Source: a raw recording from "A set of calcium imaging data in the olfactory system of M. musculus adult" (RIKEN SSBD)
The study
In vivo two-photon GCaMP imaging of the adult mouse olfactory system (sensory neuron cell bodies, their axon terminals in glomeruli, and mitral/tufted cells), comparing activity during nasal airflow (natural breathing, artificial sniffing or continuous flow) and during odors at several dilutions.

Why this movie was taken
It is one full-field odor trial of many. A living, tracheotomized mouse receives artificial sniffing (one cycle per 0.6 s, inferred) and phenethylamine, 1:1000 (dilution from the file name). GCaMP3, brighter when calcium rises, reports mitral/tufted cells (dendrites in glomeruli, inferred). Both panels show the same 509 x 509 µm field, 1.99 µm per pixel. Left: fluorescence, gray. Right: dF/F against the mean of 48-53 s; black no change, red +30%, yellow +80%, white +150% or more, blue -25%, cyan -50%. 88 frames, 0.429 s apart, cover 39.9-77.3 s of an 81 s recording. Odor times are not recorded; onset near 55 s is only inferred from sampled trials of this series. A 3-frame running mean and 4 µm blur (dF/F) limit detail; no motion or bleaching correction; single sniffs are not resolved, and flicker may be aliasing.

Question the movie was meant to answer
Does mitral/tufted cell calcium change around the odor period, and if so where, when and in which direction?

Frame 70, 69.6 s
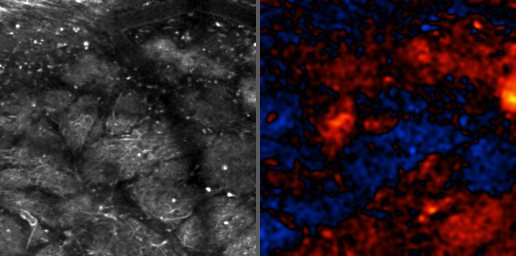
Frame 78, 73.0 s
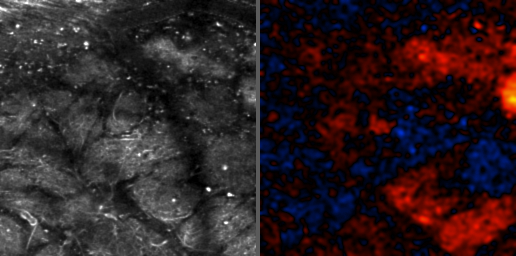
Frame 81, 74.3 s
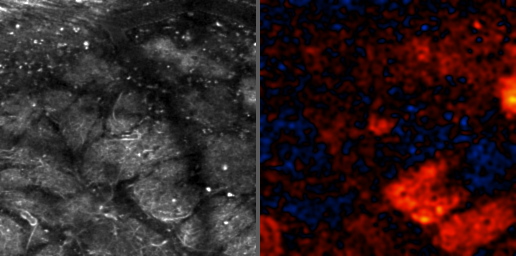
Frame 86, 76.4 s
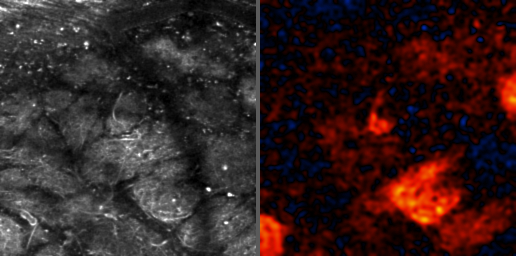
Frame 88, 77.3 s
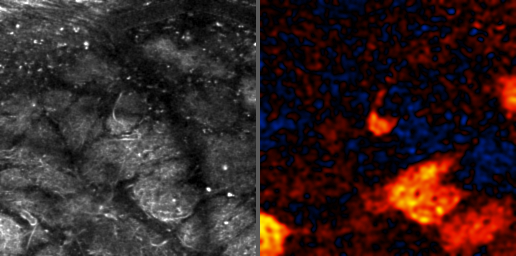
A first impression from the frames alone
Mitral/tufted tufts enter a second, slow activation several seconds after odor drive has collapsed. Frames: GCaMP3 falls to about 6% above reference near 70-71 s, then climbs for over 5 s to about 43%, still rising at the end. Tissue outlines barely move. Knowledge: GCaMP3 decay can only lower the signal, so a renewed rise needs new calcium entry. Inference: the second phase could come from release of feedback inhibition, recovery from sensory adaptation, stronger airflow drive, or residual odor. Its slow build differs from the abrupt odor onset and from the roughly 1.5 s aliased sniff rhythm. The notes say companion trials repeat it, which these frames cannot show.

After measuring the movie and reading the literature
Smell-brain unit reactivates seconds after an odor response
In one field of one mouse smelling phenethylamine, the strongest-responding cluster of olfactory-bulb output-cell dendrites falls almost to rest when the odor response ends, then slowly becomes active again over about five seconds, in 3 of 3 trials, for a reason these recordings cannot show.

First, what could not be tested. There is no blank or solvent trial, no record of odor or airflow, and no recording of the sensory terminals, so the cause of this event is open. All data are three trials of one field in one mouse with one odor.

What is seen is firm. Phenethylamine drives several glomeruli of mitral/tufted dendrites. In the strongest, calcium stands at about three times baseline, collapses from about 67 s, reaches a minimum of +5 to +9% near 70-71 s, and then climbs. The gain by 75.5-78 s is 47, 48 and 43 points in the three trials, against pre-odor changes of at most 3. In the main movie it is still rising at the end; in the other two it flattens. The trials are separate recordings, since single-frame noise is uncorrelated, and the maps of the rise agree (r about 0.9).

Imaging and processing do not explain it. The frame moves at most 0.25 pixel, the surrounding ring barely follows, and bright puncta keep their contrast over the rise. Averaging over three frames blurs timing by about a frame; the display gamma changes the size (about 35 instead of 46 points) but not the shape. The excerpt hides the last 4 s. Indicator decay cannot turn upward (established knowledge), so renewed calcium entry is the fair reading.

The event is narrow. Two of 7 odor-excited regions reactivate strongly: this glomerulus and the lower part of a small one. One glomerulus suppressed during odor also rises late. The other five excited regions do not, among them one that responded by +125%. I had thought the late state partly restored the odor pattern; without the strong glomerulus that correlation vanishes (0.09, 0.11, -0.05).

Three causes stay close. Lingering or returning low-level odor, acting on sensitive glomeruli as they recover, is my first choice at about 35%. The onset-then-suppression behaviour of the corner glomerulus in 2 of 3 trials supports it; the failure of early response to predict the late rise, and a second corner that is early but does not return, speak against it. Bulbar rebound and a rig event near 71-72 s are each about 30%. The first reader's phrase "after odor drive has collapsed" is an inference: the response collapsed; the odor was not measured.

The record carries no paper text, and the likely source could not be opened. The nearest paper opened, PMC13066794, reports seconds-long OFF activity in mouse mitral/tufted glomeruli, in glomeruli largely distinct from ON responders. What is left as new is a delayed return in a strong ON glomerulus. Blank trials on the same rig, a photoionization trace at the nose, and terminal imaging would decide.

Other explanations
1. Bulbar rebound: release of inhibition or an OFF response (about 30%).
For: glomerular OFF responses are known; the corner glomerulus goes from suppressed to excited; the lower part of the small glomerulus rises about twice as much as the upper for a similar odor response (possibly two neighbours).
Against: about 4 s delay; the strong glomerulus is an ON responder, whereas published mouse ON and OFF ensembles are nearly exclusive. With the strong glomerulus excluded, late and odor patterns are uncorrelated rather than inverted, which is weak evidence either way in so few glomeruli.

2. Rig event near 71-72 s, such as a valve, odor-line leak or airflow change (about 30%).
For: leaves the minimum at 71.7-72.6 s in 3 of 3 trials; no stimulus trace. A slow leak cannot be told from the best explanation.
Against: 5 of 7 odor-excited regions do not follow, and the rise takes about 5 s.

3. Focus, drift, brightness, bleaching or processing (under 5%). The 3-frame running mean (1.3 s) can shift times by about a frame but cannot make a 5 s rise; gamma changes size only; the excerpt ends at 77.3 of 81 s and hides the end of the rise. Against: checks.

4. Spontaneous fluctuation (under 2%): 3 of 3 time-locked, pre-odor changes at most 3 points.

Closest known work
Nearest: PMC13066794 (passages opened). Mouse mitral/tufted glomerular calcium shows OFF activity lasting seconds. Same: cell type, compartment, post-odor activity; the corner and right-edge glomeruli here (suppressed or weak ON, strong later) fit it. Differs: there ON and OFF ensembles are nearly exclusive and anticorrelated. What is left as new: one strongly ON glomerulus, and part of a second, reactivating after falling nearly to baseline for about 4 s.

- PMC3578271 (passages opened): OFF responses in juxtaglomerular cells and 2% of responding glomerular regions; transient at offset, a class separate from ON.
- PMC4219419 (passages opened): occasional mitral OFF responses, none in almost 1000 tufted cell-odor pairs; no slow second phase in passages read.
- PMC5960692 (passages opened): Drosophila post-odor calcium patterns that develop after offset and last seconds.
- PMC4585128 (passages opened): glomerular habituation in mouse, mainly peripheral, recovering over minutes; this is slower than the seconds needed by the adaptation idea.
- PMC9352350 (passages opened): TAAR4/beta-phenylethylamine and dorsal amine glomeruli; not late dynamics.
- PMC8275716, PMC3610170, PMC6597857, PMC6826284, PMC13684750 (passages searched): no second rise in passages shown; PMC3610170 notes that sniff bursts at offset can give apparent responses in awake mice.
- Patterson et al. 2013 "odor afterimage": memory only, not opened.

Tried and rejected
- Drift, repeated frames, global brightness: rejected. Focus change large enough: rejected. Saturation: does not affect dip or rise.
- Slow indicator decay: rejected, because the signal turns upward.
- My own earlier claim that the late state restores the odor pattern: rejected; r falls to between -0.05 and 0.11 without the strong glomerulus.
- "Earliest responders reactivate": not supported (partial r 0.07-0.13).
- "Every strong odor responder reactivates": rejected (upper-right glomerulus).
- "Only some dendrites within the strong glomerulus rise": rejected; halves give equal rise/odor ratios, 0.20-0.23.
- Late pattern as continuation of the immediate offset pattern: rejected; right-edge, lower-right and top activity is already present by 70-71.5 s and does not share the ramp.

